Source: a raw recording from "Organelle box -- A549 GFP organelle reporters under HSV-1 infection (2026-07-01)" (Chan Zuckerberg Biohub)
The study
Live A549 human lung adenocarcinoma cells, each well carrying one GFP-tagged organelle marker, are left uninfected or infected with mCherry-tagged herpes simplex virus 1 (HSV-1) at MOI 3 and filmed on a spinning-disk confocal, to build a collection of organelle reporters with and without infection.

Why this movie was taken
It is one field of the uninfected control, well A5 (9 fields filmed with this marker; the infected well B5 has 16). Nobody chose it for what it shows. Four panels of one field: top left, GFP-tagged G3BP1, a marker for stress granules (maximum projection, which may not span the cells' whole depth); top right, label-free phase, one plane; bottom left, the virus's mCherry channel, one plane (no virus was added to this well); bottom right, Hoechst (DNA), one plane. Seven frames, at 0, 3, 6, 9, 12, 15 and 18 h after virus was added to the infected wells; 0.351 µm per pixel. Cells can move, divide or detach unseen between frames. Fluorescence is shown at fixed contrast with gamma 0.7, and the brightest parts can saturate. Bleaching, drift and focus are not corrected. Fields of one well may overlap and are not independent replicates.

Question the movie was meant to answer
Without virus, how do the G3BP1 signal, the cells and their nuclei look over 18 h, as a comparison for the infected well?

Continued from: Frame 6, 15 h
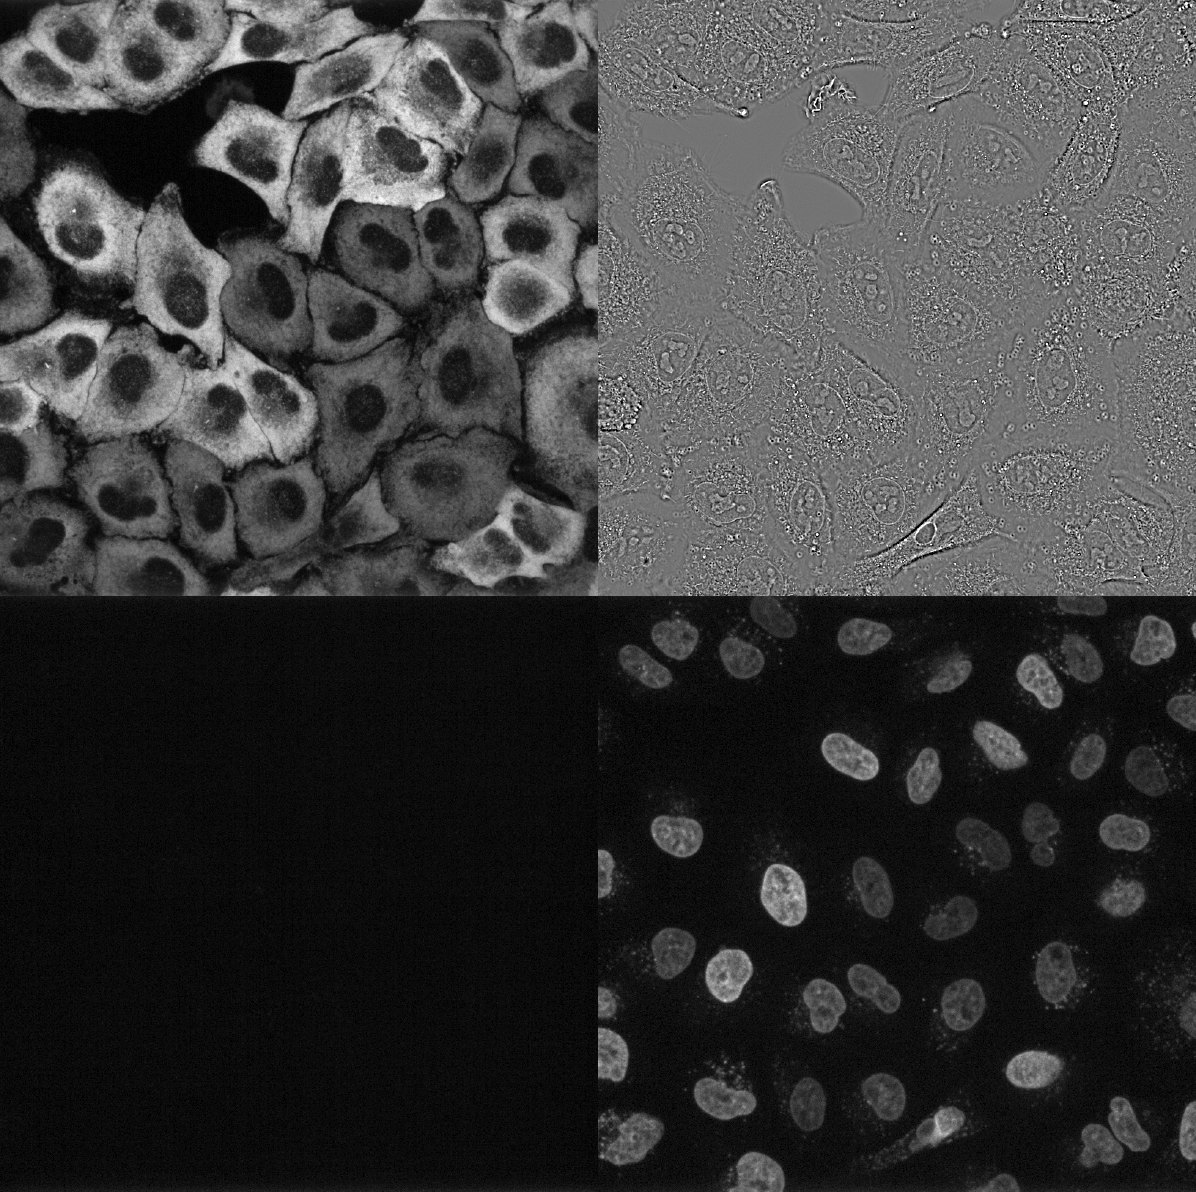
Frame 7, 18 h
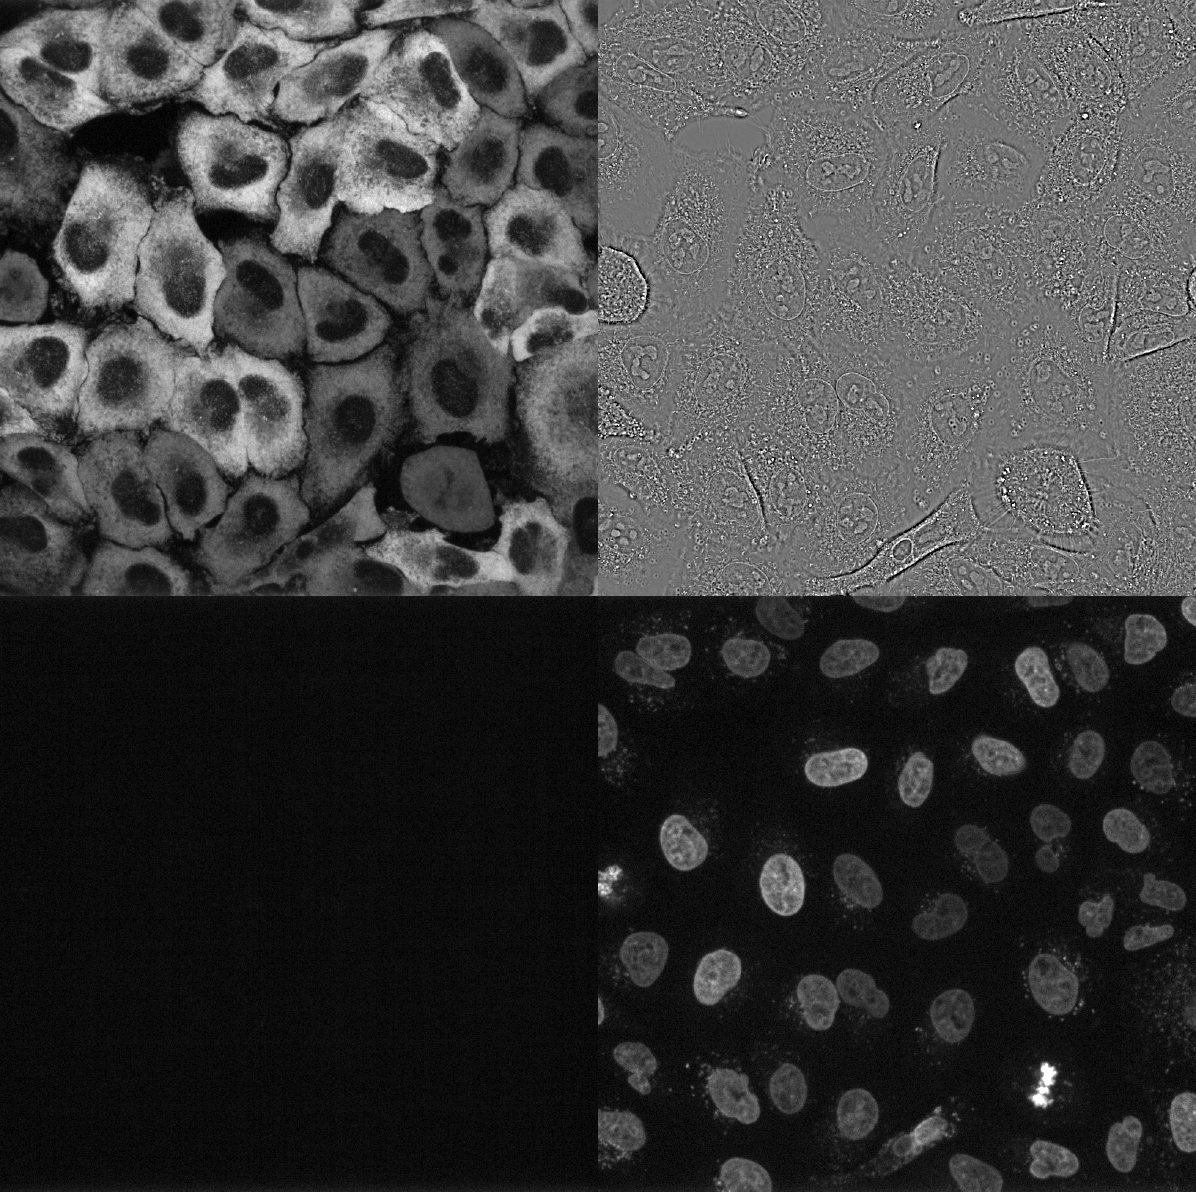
The uninfected sheet is still proliferating at the end of the movie, without a stress-granule response. The large, dim cell near the lower right has contracted from its neighbours and rounded up, keeping thin retraction fibres; its condensed chromosomes form an uneven bar, consistent with late prometaphase or metaphase. G3BP1 now spreads through the whole cell, except for a faint shadow at the chromosomes. A cell at the left edge is also in mitosis, with clumped chromosomes.

Small, irregular nuclei now lie where the bright cell contracted at 15 h, supporting mitotic entry. There are three, so either it divided in two while a neighbour moved in from the field edge, or it divided abnormally. G3BP1 is much dimmer around one of them, as for a different cell, but all three have similar Hoechst signals in this plane, so the choice stays open.

The spindle-shaped cell remains attached and much as before, so it has not clearly failed. Spreading cells have nearly closed the upper gap. The left-hand G3BP1 punctum has faded to faint specks, a detached-looking nuclear lobe persists, and mCherry remains empty. Rounding and lobed nuclei alone therefore cannot indicate infection.

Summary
These uninfected A549 cells keep GFP-tagged G3BP1 dispersed in the cytoplasm and largely outside interphase nuclei from 0 to 18 h. From other work, stalled translation initiation would release mRNAs that condense with G3BP1 into stress granules. No cell shows that response: only scattered puncta appear, never clustered, and one followed from 12 h had faded to faint specks by 18 h.

The cells meanwhile proliferate and spread, from covering about 58% of the field to 86%. A metaphase cell at 0 h was replaced by two daughters by 3 h. Several large, dim cells gave way to smaller pairs by 6 and 9 h, and the ring-chromosome cell of 6 h left a bright pair by 9 h. Two cells are in mitosis at 18 h. Rounded mitotic cells carry G3BP1 throughout, as expected after envelope breakdown. Nuclei with early-G1 appearance hold about 0.4 of the cytoplasmic G3BP1 level and fall to about 0.2–0.3 within 3 h. Daughters flatten into the open space, nearly closing the upper gap by 18 h. Lobed nuclei are common at 0 h, rarest at 15 h and common again at 18 h.

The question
This movie answers the question clearly for this field, but only partly as a baseline for the well. Without virus, G3BP1 stays diffuse in all seven frames, mCherry stays empty, and the cells divide into a denser sheet with no clear death. Frames 0 and 18 h show the overall change; 6, 9 and 18 h show mitotic rounding and G3BP1 redistribution, and 0, 6 and 9 h show lobed nuclei, so neither rounding nor lobing by itself indicates infection. Granules lasting under 3 h could be missed.

Two other uninfected fields (A5_0, A5_8) also lack clustered foci. In three infected fields (B5_0, B5_6, B5_11), a minority of cells carry many bright G3BP1 foci, mostly at 6–12 h, so this reporter can form foci and their absence here is informative, although nothing tests whether those foci are true stress granules. The infected cells also retract, grow dimmer in G3BP1, gain mCherry from about 9 h and show Hoechst pushed to the nuclear rim, often rounding without condensed chromosomes. Those features separate infection from this baseline better than rounding or lobing do.

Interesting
1. Nuclear lobing changes within hours, but not in one direction. The compact central pair is strongly lobed through 9 h, then flattens, and its nuclei are less lobed by 15–18 h. By outline, lobed nuclei number 9 of 26 at 0 h, 3 of 34 at 15 h and 9 of 35 at 18 h; in field A5_0 they rise from 3 of 25 to 17 of 38 as that sheet closes, though touching nuclei inflate such counts. Spreading may unfold nuclei and crowding refold them; in MCF10A cells, nuclear wrinkles become more frequent with density (PMC13650492). My confidence in any one cause is low. Test it on micropatterns of different area and density, with actomyosin or LINC-complex inhibition and lamin staining.

2. Reporter level looks inherited: the brightest cell appears to leave a pair about equally bright, and dim cells dim pairs. This could reflect integration number or promoter silencing, or simply shared cytoplasm. I am fairly sure of the pattern, given lineage gaps. Sort bright and dim cells, regrow them and measure GFP and copy number, then compare arsenite-induced granules.

3. One multilobed cell apparently never divides, and becomes spindle-shaped with Hoechst smeared into its cytoplasm at 15–18 h. It may be arrested or have a ruptured nucleus, or Hoechst may mark lysosomes. My confidence is low. Film every 10 minutes with an NLS reporter, cGAS and a lysosome dye.

